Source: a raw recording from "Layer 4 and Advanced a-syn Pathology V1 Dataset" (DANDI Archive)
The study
Alpha-synuclein preformed fibrils, which seed Lewy-like aggregates as in Parkinson's disease and Lewy body dementia, were injected into mouse primary visual cortex (V1). Neuronal calcium was then imaged there in living mice, in layer 4 at 3-6 months after injection and, in another mouse line, at 11-13 months.

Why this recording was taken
It is one of many, a spontaneous activity run from Scnn1a-Cre:GCaMP8s mouse 1157, 3 months after injection. The file does not say whether this mouse got fibrils or was a control. Two-photon imaging of GCaMP8s, a calcium indicator mainly in layer 4 excitatory neurons; it brightens when they fire and does not label aggregates. Left: fluorescence, fixed contrast. Right: same field, dF/F above each pixel's 30th percentile in this clip, 0% (black) to +81% (white); falls below baseline are not shown, fine speckle is noise and embossed edges are tissue motion. Raw rate 10 Hz; 4 raw frames averaged per frame (0.4 s), so brief events are blurred. The clip covers 59.6 s (150 frames) of a longer run. Frames were rigidly aligned, resized and smoothed; no bleaching correction. Depth and scale are not recorded; the picture may be rotated or mirrored.

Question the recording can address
Which cells change in brightness without a set visual stimulus, when, and how are these changes distributed over the field and in time?

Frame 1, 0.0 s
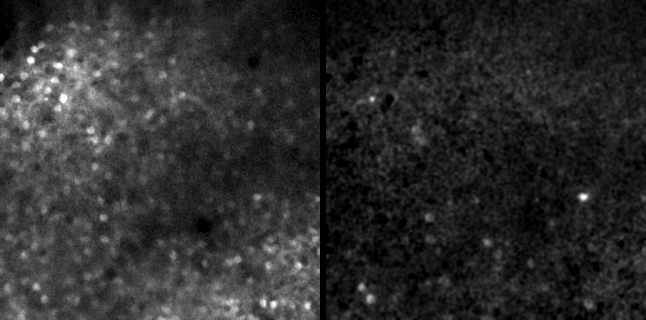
Layer 4 excitatory neurons of mouse visual cortex, mostly the GCaMP8s-expressing cells here, normally receive thalamic visual input and excite one another and the layers above, while unlabelled inhibitory cells hold them in check. Spikes open voltage-gated calcium channels, and calcium binding brightens GCaMP8s, whose signal outlasts the spikes. With no set stimulus, the activity reflects ongoing thalamic and cortical drive and behavioural state. The study asks whether seeded alpha-synuclein pathology alters such firing, but this mouse's treatment is unknown and aggregates are unlabelled, so this clip can show only activity.

The network is in a sparse state now: most somata sit near baseline while a few carry raised calcium. The strongest is a modest-looking soma bordering one of the two brightly labelled groups; a neighbouring pair far from it is weaker. The brightest resting soma in the other group is not above its baseline, so resting brightness probably reflects expression, focus or steady calcium more than current firing. A small point with a faint curved tail near that soma may be a neurite, though tissue motion could contribute. The dim zone between the groups still contains somata, so uneven expression, depth or overlying vessels could explain it; the round dark gaps are probably vessels.

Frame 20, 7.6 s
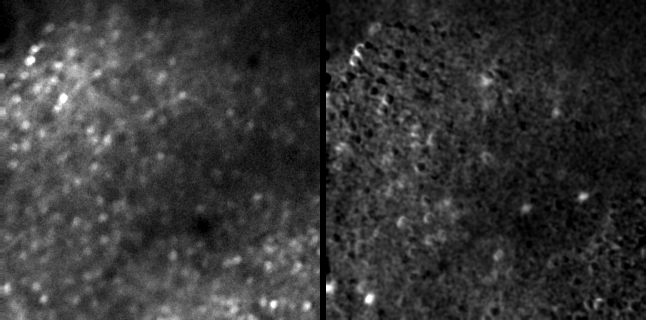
The active set turns over cell by cell, while a few neurons keep their calcium raised. The strongest soma from the start stays elevated throughout; GCaMP8s signals from brief firing usually fade within about a second or two, so this cell is probably firing repeatedly. One member of the distant pair also stays active and is stronger at the end, while its partner fades. A soma near the persistent cell jumps up at 0.8 s and declines over about 6 s, much slower than the indicator, so its firing probably tapers off.

The diffuse signal swells and collapses across the field several times, most at 3.2, 4.4 and 5.2 s. The cells stay well resolved through these pulses, so they probably report summed calcium in axons and dendrites rather than lost focus; in layer 2/3 of V1, neuropil fluctuates coherently over at least 200 µm (PMC5519560). Around 5.2 s several scattered somata are up together on one pulse and some stay raised after it ends at 5.6 s, so shared input probably recruits only a subset.

At 7.6 s the tissue moves and blurs, so paired bright and dark edges in the labelled groups are not firing. The animal probably moved, but its behaviour is not shown.

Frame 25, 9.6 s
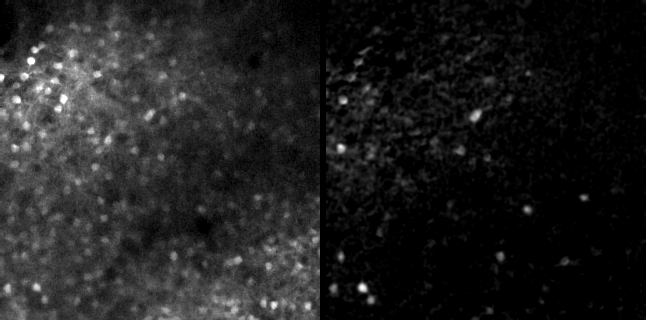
Neurons near one another follow different time courses, so nearness does not mean firing in lockstep. The persistently active soma stays strong to 8.8 s and then dims, while the nearest other active cell rises to a peak at 8.4-8.8 s and declines with it, remaining slightly the stronger at 9.6 s; both probably slow their firing, so activity is not simply handed from one to the other. In the distant pair, the partner that had faded recovers abruptly at 8.0 s and overtakes the other. Within and beside the denser labelled group, a few somata build up over 8.8-9.6 s, including an elongated profile that could be two touching cells; another soma below them peaks at 8.4 s and fades over the next second, consistent with one brief burst.

Many somata are up together at 8.8 s, more than at any earlier moment, while the diffuse signal is high. That signal then collapses across the field by 9.2 s. The tissue had already sharpened by 8.8 s, so refocusing after the movement does not explain the collapse; falling calcium in the neuropil is more likely, and the active somata outlast it.

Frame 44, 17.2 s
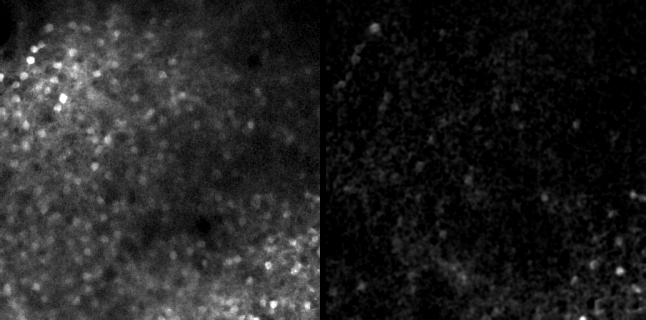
The local network passes through a brief shared burst and then a lull. Over 10.0-10.8 s several somata in and around the denser labelled group peak while most neighbours stay low, so a shared input or recurrent excitation probably recruits only a subset. The diffuse signal peaks at 10.4 s over that group and hardly rises in the second, as expected of regional neuropil activity, and it has largely gone by 10.8 s while the somata stay bright. The elongated profile beside the group now shows two lobes of unequal brightness, supporting two touching cells. These signals have mostly fallen by 12.0 s and are faint by 13.6 s, as expected when firing stops and calcium is cleared.

The soma bordering the second group, active since the start, recovers and stays high through the lull, probably through continued firing; it declines from 14.4 s as a nearby cell brightens for about 2 s.

A diffuse pulse crosses the whole field at 14.0 s with few somata joining, so neuropil and somatic output can separate. The brightest resting soma brightens just after it, by 14.4 s, and fades over about a second, a candidate for brief firing. By 17.2 s the strongest somata lie in the second group, while one cell edging the first, active at 10.8 s, is modestly raised again.

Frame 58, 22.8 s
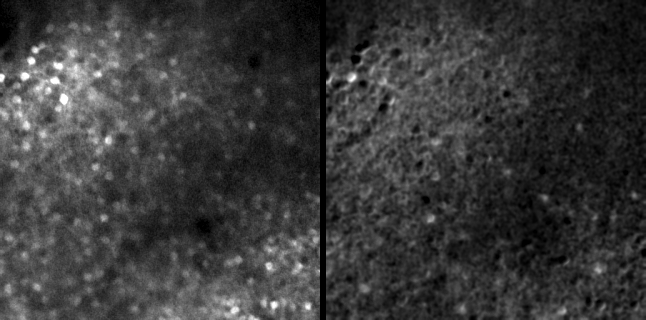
Two neurons give the best evidence of firing here. The strong soma in the second group stays raised through 20.4 s, then halves by 20.8 s and is faint after 22.0 s, as expected when repeated firing stops and calcium is cleared. A cell beyond that group's edge brightens to a peak near 20.0 s and outlasts it, still raised at 22.0 s. Both stay visible when the diffuse signal is low, so haze alone cannot explain them.

At 20.0 s several scattered somata, some in the sparsely labelled zone, brighten together during a field-wide diffuse rise, and most are much weaker by 20.8 s. The tissue is neither displaced nor blurred then, so a brief shared input reaching neuropil and a subset of cells is the better reading; the somata that look dark are probably quiet cells among active processes. A similar diffuse rise at 22.8 s, when one of the same somata reappears, comes with clear tissue movement, so individual somatic rises at that moment are less certain.

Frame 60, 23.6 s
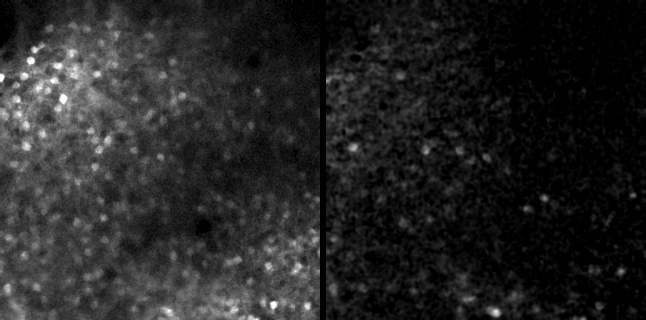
A small, scattered set of neurons keeps raised calcium as a field-wide diffuse pulse ends. The tissue has already settled and looks sharp by 23.2 s, yet the diffuse signal stays high until it collapses at 23.6 s, even in the sparsely labelled zone. Ending neuropil input followed by fast GCaMP8s decay therefore fits better than refocusing. The animal's movement and the neuropil activity could share a cause such as arousal, but behaviour is not shown.

Two cells are the best candidates for firing. A soma in the second group brightens abruptly at 23.2 s and stays strong at 23.6 s; one at the edge of the sparse zone, already faint at 22.8 s, is raised throughout, and its neighbour becomes clear only at 23.6 s. By contrast, two somata prominent during the movement have weakened by 23.2 s, so displacement may have exaggerated them.

Beside the first group, one soma is raised from 23.2 s and a loose row farther along stands out at 23.6 s. Shared input could have recruited them; their persistence would help decide.

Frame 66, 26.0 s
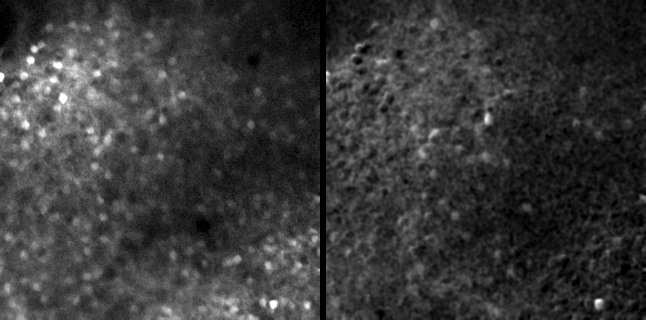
The local network drops into a deep, short lull, then a few neurons brighten as the tissue moves again. The loose row beside the first group is much weaker by 24.0 s and almost gone by 24.8 s, which fits brief firing followed by calcium clearance and argues against a lasting new focal plane. The strong soma in the second group fades over the same period, while one of the sparse-zone pair outlasts its partner, faint but visible at 24.8 s. Nearly the whole field is then at or below baseline, so somatic and neuropil activity are probably low, though falls are hidden.

At 25.6 s a cluster beside the first group and an elongated soma farther out brighten; the cluster weakens by 26.0 s, but the elongated soma stays strong. Its thin extension could be a dendrite or motion smear. A soma with high resting brightness in the second group rises sharply by 26.0 s. Its filled profile, among neighbours showing only paired edges, suggests firing. The diffuse signal returns across the field at the same time; motion blurs the frame, but blur would not brighten the tissue overall, so neuropil input probably contributes most.

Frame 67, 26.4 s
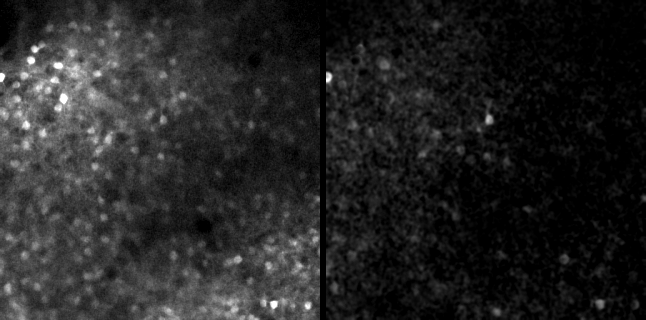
The tissue settles and a few neurons keep raised calcium, best shown by the elongated soma beyond the first group. It stays strong as the haze collapses and the paired edges largely disappear, so neither defocus nor displacement easily explains it; it is probably still firing, or has only just stopped. Its thin extension is now sharper and still joined to the soma, which favours a dendrite over the motion smear considered earlier. Spikes travelling back into a dendrite can open calcium channels there, which could light it up, though a neurite of another cell crossing here would look similar.

The high-resting soma in the second group has dimmed but remains raised. Calcium clearance fits, but so does refocusing, so its earlier rise is less certain evidence of firing. A soma at the outer edge of the first group is strong, and a rounded one within that group emerges faintly. The cluster beside the group keeps fading, while weak neighbours become clearer, perhaps only because the haze lifted.

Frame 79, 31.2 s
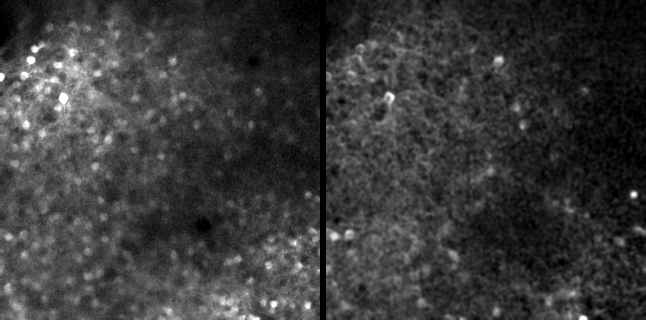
The network falls into another deep lull, then activity returns unevenly. The elongated soma is still strong at 26.8 s, faint by 27.2 s and lost by 28.0 s, so it had probably stopped firing by about 26.8 s and cleared its calcium. Nearly the whole field is then at or below baseline, as at 24.8 s, which fits low somatic and neuropil activity; one faint soma in the second group remains an exception.

The diffuse signal is back by 29.6 s with paired edges, so movement clouds this phase. At 30.0 s one soma in the moderately labelled tissue beyond the first group brightens sharply. That cell is the best evidence of new firing: it stays strong at 30.4 s, when the diffuse signal is low and the tissue steady, and at 31.2 s, when its neighbour joins it. Shared input or excitation between the cells could link them.

At 31.2 s many scattered somata switch on together with a field-wide diffuse rise. The tissue is nearly still and well resolved, so displacement or defocus explains little of it; a shared input reaching neuropil and a subset of cells is more likely. The brightest resting soma is among them, with a bright rim around a dimmer centre, while the dark patch beside it is probably a neighbouring cell that stays quiet.

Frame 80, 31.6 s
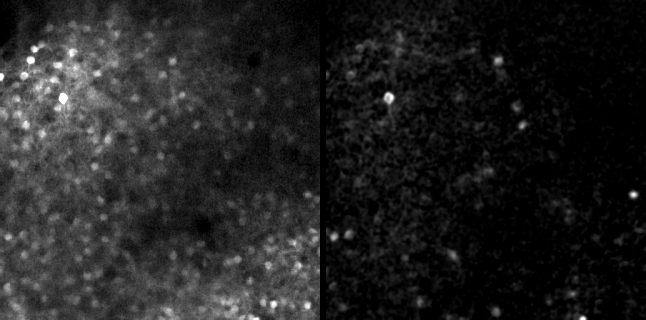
The network is left with a scattered set of neurons holding raised calcium as the diffuse signal collapses across the field within 0.4 s. The tissue was as well resolved before the collapse as after it, so this is probably neuropil input ending, followed by fast GCaMP8s decay, rather than refocusing.

The pair in the moderately labelled tissue beyond the first group stays up, only slightly dimmer, as does an elongated soma nearby. A compact soma at the edge of the sparse zone and several others scattered across the field also outlast the diffuse pulse. This strengthens the case that a dispersed subset fired with it, through a shared input whose source, including arousal, is not shown.

The brightest resting soma now has a fuller bright profile. A slightly dimmer centre would fit indicator largely excluded from the nucleus. A fine process below it is joined to the soma and is also visible in the plain fluorescence, so it is probably a dendrite sharing the calcium rise.

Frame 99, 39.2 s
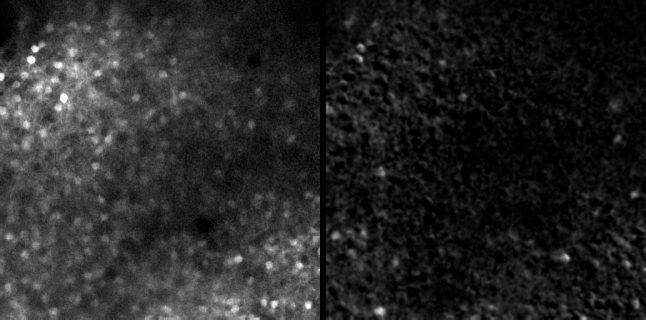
The scattered ensemble breaks up cell by cell, and one neuron far outlasts the rest. The compact soma at the sparse zone's edge stays strong through 36.0 s, under both low and raised diffuse signal, so it is probably firing repeatedly; it weakens by 36.8 s and is only modest afterwards. Another sparse-zone soma stays weakly raised from 34.0 s.

The brightest resting soma has dimmed by 32.8 s and is lost by 34.0 s, as calcium clearance predicts. The process below it fades from the calcium signal sooner, although it remains faintly visible by its resting fluorescence; faster clearance in a thin process would explain this. One of the moderately labelled pair fades before its partner, arguing against purely shared drive.

At 36.8 s activity is low. By 38.0 s a diffuse rise covers the brightest soma's group and the moderately labelled tissue, but not the sparse zone; with the tissue steady and sharp, regional neuropil input is the likelier cause. A soma in the moderately labelled tissue also climbs from 38.0 s. An elongated soma bordering the other group rises from 38.4 s and keeps a filled profile through the motion at 39.2 s, a candidate for new firing.

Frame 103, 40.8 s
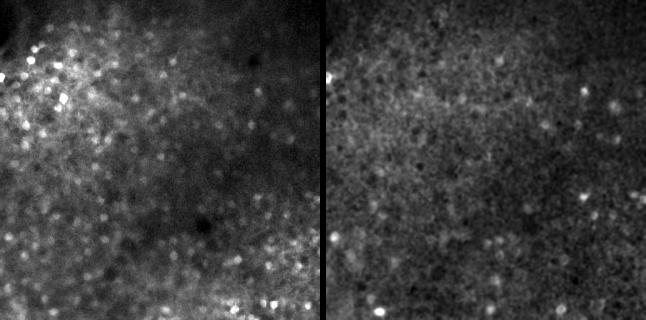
The network recruits neurons in staggered fashion while others drop out. One soma in the moderately labelled tissue beyond the brightest soma's group strengthens from 39.2 s and stays strong through 40.8 s, before and during the diffuse rise, so it is probably firing repeatedly. A small group nearer that group stands out at 40.0 s, one member having been raised since 38.0 s, and is weakening by 40.8 s, as after a brief burst. The elongated soma bordering the other group fades over 1.6 s, consistent with its proposed firing stopping, though displacement could contribute. Two compact somata become strong only at 40.4-40.8 s: one in the sparse zone, and one bordering the second group that was active through the first 16 s and now re-engages.

The diffuse rise starts around the brightest soma's group at 40.0 s and spreads across most of the field, weakest in the sparse zone. It is greatest at 40.8 s, when the paired edges have gone and the cells are especially well resolved, so neither displacement nor defocus explains it. Shared neuropil input is the best reading, with the remaining dark somata being cells that do not join in.

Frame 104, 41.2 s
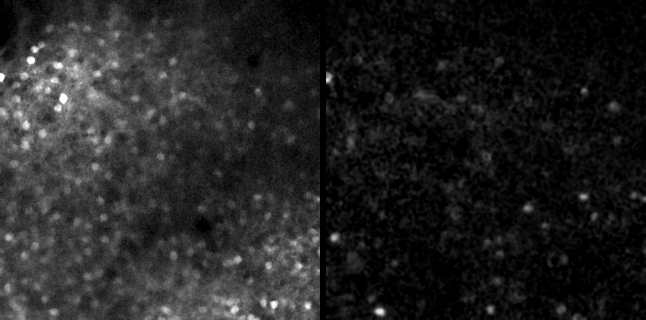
The diffuse signal drops out across the whole field within 0.4 s, leaving a few neurons with raised calcium. The tissue was already sharp at the peak, so neuropil input probably ended abruptly and fast GCaMP8s decay did the rest. Faint partial arcs in and beyond the brightest soma's group now stand out as complete rings, as expected when cytoplasmic indicator surrounds a darker nucleus and the glowing neuropil around the cell subsides.

The strong soma in the moderately labelled tissue stays up with little diffuse signal to inflate it, so it is probably still firing or has only just stopped. A second soma there and one at the outer edge of the brightest soma's group also persist. The two late compact somata diverge: the one in the sparse zone dims sharply, while the one bordering the second group remains clear. A soma beside the round dark gap, probably a vessel, becomes stronger as the diffuse signal falls, which a general brightness change would not produce, so it is a candidate for new firing.

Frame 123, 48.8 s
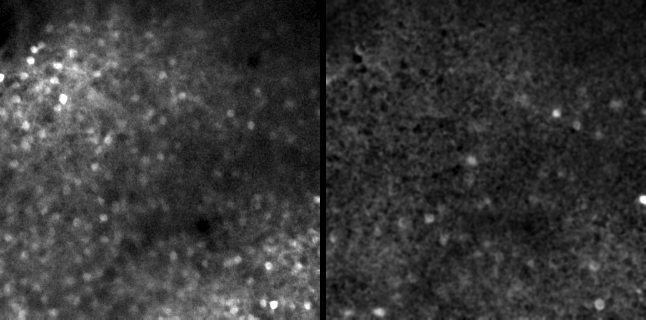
The network falls nearly silent, then neurons rejoin at different times rather than as one burst. At 42.0-42.4 s almost every cell is at or below baseline; the candidate beside the dark gap is faint, then rises again briefly at 43.2 s.

The strong soma in the moderately labelled tissue dims but never disappears, recovers by 43.6 s and stays high to 48.4 s, joined by a neighbour from 45.6 s, probably firing in repeated bouts. Another soma there brightens at 43.2-43.6 s, weakens by 46.4 s despite a diffuse rise, and peaks again at 47.2 s as the diffuse signal falls; defocus would not easily produce that pattern. A local diffuse patch at 43.6 s could be neuropil or cells just out of focus.

A soma beside the other group, cut by the field edge, turns on at 44.8 s, as the tissue moves, but remains raised after it settles, so it is probably firing. One soma bordering the sparse zone brightens from 46.8 s, peaks at 47.2 s and persists. Another, inside that zone, becomes strong only at 48.8 s with a field-wide diffuse pulse, so shared input may have recruited it.

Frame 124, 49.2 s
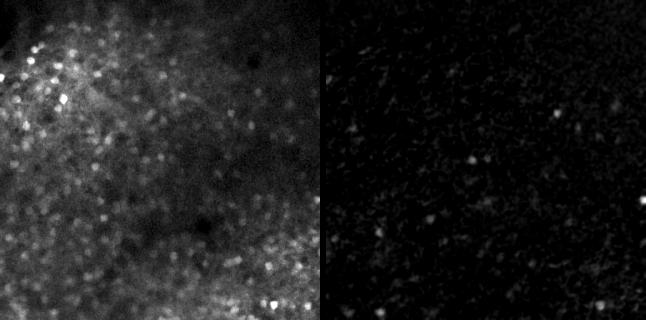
The network is left with a dispersed handful of neurons holding raised calcium as the diffuse signal collapses across the whole field within 0.4 s. The cells were well resolved both before and after, so ending neuropil input explains this better than refocusing does.

The soma cut by the field edge stays strong, so it has probably kept firing. The sparse-zone soma that became strong with the diffuse pulse remains clear without it, which makes its own firing more likely. The soma bordering that zone also persists, and a weak neighbour becomes visible beside it.

In the moderately labelled tissue, neighbours diverge: one soma, faint a moment ago, strengthens, a second dims but remains, and a ring-shaped cell between them disappears. New firing in the first and calcium clearance in the third fit.

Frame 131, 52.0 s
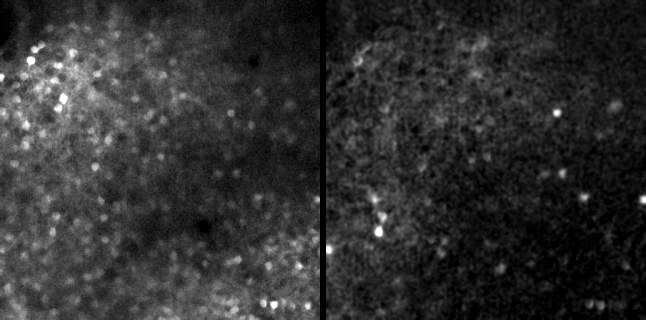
The network shifts its activity toward the sparse zone, then a local group in the moderately labelled tissue joins abruptly. The sparse-zone soma that was already active strengthens by 50.0 s and stays strong through 52.0 s. It remains clear at 51.2 s, when nearly the whole field is at or below baseline, so the diffuse signal cannot explain it; repeated firing probably does. Two more somata join in turn, one in that zone at about 50.0 s and, at about 50.4 s, the cell bordering the second group that was active at the start; both outlast that lull. Meanwhile the soma bordering the zone fades by 51.2 s, as calcium clearance predicts. The cell cut by the field edge dims and recovers, through a pause in firing or movement.

In the moderately labelled tissue, one soma active at 49.2 s fades, returns at 51.6 s and is intense by 52.0 s, with close neighbours now up beside it. Shared input or recurrent excitation could recruit them: a diffuse rise accompanies their onset and persists at 52.0 s, when the tissue is sharp. Dark somata within it fit quiet cells among active neuropil.

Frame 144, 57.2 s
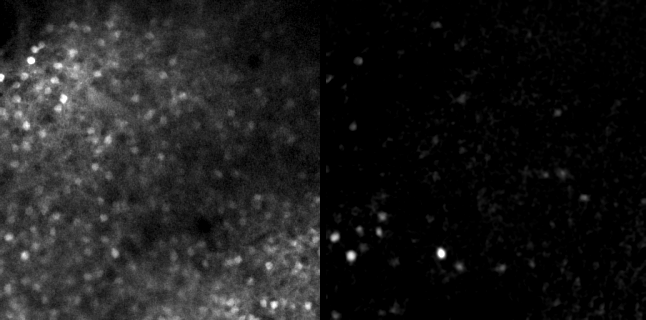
Activity moves from the sparse zone into the moderately labelled tissue, where neurons join one after another. Of the close neighbours there, one is strong at 52.0 s and the other catches up by 52.8 s. A soma between that tissue and the other group has also turned on by 52.8 s. It stays strong through 57.2 s, including when the diffuse signal is low at 54.4 and 57.2 s, so it is probably firing repeatedly. By 55.6 s two somata farther out in the moderate tissue are strong as the first neighbours dim; a third peaks near 56.0-56.4 s and fades.

These steps take around a second or more, whereas synaptic transmission takes milliseconds, so a simple relay from cell to cell is unlikely; slowly varying shared drive or independent bouts fit better.

Meanwhile the strongest sparse-zone soma is still strong at 54.4 s but weak by 55.6 s, as calcium clearance predicts. The cell cut by the field edge fades too. The diffuse signal rises and falls several times over this bout and is gone at 57.2 s, probably neuropil activity ending, as the cells were well resolved throughout its last peak.

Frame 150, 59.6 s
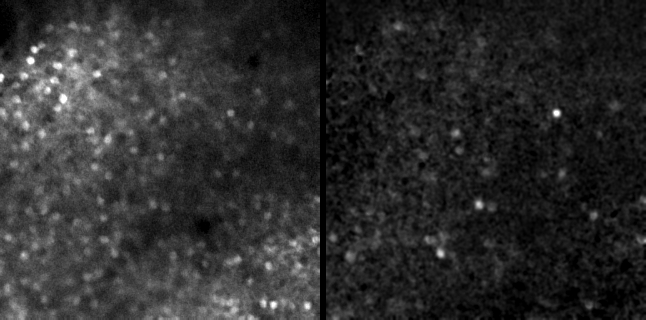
The network recruits a scattered set of neurons almost together as the previous local bout winds down. At 58.0 s, one sparse-zone soma, already faint beforehand, and two somata between that zone and the more densely labelled tissue become strong within 0.4 s; a close neighbour of one joins weakly. All three stay clear at 58.4 s as the diffuse signal collapses, so haze alone cannot explain them. Shared input could recruit them together, and the diffuse rise just before, from 57.6 s, would fit its arrival in the neuropil; the tissue is nearly still and well resolved at the onset, so a focus change is unlikely.

Their calcium then diverges. The sparse-zone soma stays strong through 59.6 s, probably by continued firing, whereas one of the others drops markedly by 58.8 s and the third declines more slowly. Later firing therefore probably differs between cells even if one input started them.

Meanwhile, the soma between the moderate tissue and the other group dims from 58.0 s, and the active cells farther out fade more gradually, consistent with reduced firing and calcium clearance. The weak diffuse signal returning by 59.6 s is probably another neuropil rise.

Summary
Layer 4 excitatory neurons combine thalamic and cortical input; their spikes admit calcium, which brightens GCaMP8s. Without a set stimulus, this network kept a small, changing set of cells active over a pulsing diffuse signal. One strong soma stayed raised from 0 to about 15 s, with a brief dip near 9.6 s. A burst around the first labelled group peaked near 10.4 s. The network fell nearly silent around 24.8, 28.0, 34.8 and 42.0-42.4 s. A dispersed subset switched on together at 31.2 s, then broke up cell by cell, one neuron staying strong to about 36 s. Neurons in the moderately labelled tissue joined in staggered bouts at about 43-48 and 52-57 s, while sparse-zone cells were active at about 49-54 s. Three scattered neurons rose together at 58.0 s, then diverged. The diffuse signal rose by up to about 24% across the field, in pulses typically 1-3 s apart that often ended within 0.4 s. Cells stayed sharp through most pulses, so these are probably neuropil calcium, which is coherent over at least 200 µm in layer 2/3 of V1 (PMC5519560); movement overlaps some of them, as at 7.6, 22.8, 26.0 and 44.8 s.

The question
This movie answers it partly. Scattered somata in all regions, including the sparse zone, changed brightness at different times, from brief rises to bouts lasting several seconds. The clearest cases are somata bright under little diffuse signal: 31.6, 51.2, 54.4 and 58.4 s. Near-simultaneous rises occurred, best at 31.2 and 58.0 s with the tissue nearly still, but most cells did not join, and neighbours often diverged. By contrast, the diffuse signal moved together in all regions, though not equally: at 10.4 and 38.0 s it favoured the first group. Single-cell rises at 22.8 and 26.0 s are less certain because the tissue moved. Uneven labelling biases the spatial picture, and without spikes or behaviour, firing rates and synchrony cannot be established. The clip cannot show any effect of alpha-synuclein.

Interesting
1. Some neurons re-engage: the soma bordering the second group is raised from 0 to about 15 s, again at about 40-41 s, and from 50.4 s for several seconds. Such cells may be more excitable or share preferred inputs. I am fairly sure of the rises, unsure of the cause. Traces over the full run, then visual tuning of the same cells, would test this.

2. Field-wide neuropil pulses may mark shared input that recruits only a subset of somata: more somata tend to be raised when the diffuse signal is high, as at 31.2 s, yet few join at 14.0 s. Confidence is moderate; a small common change in illumination could add to the pulses, and arousal could drive both. Recording pupil, locomotion and field potential, with a calcium-insensitive red marker, would separate these.

3. The brightest resting soma is not raised at 0.0 s yet is strongly raised at 31.2-31.6 s, with a dimmer centre and a process joined to it. Its high resting signal may reflect expression rather than lost responsiveness, the centre an indicator-poor nucleus and the process a dendrite. I am moderately sure. A nuclear marker, z-stacks and later phospho-synuclein staining would test expression, focus and pathology.

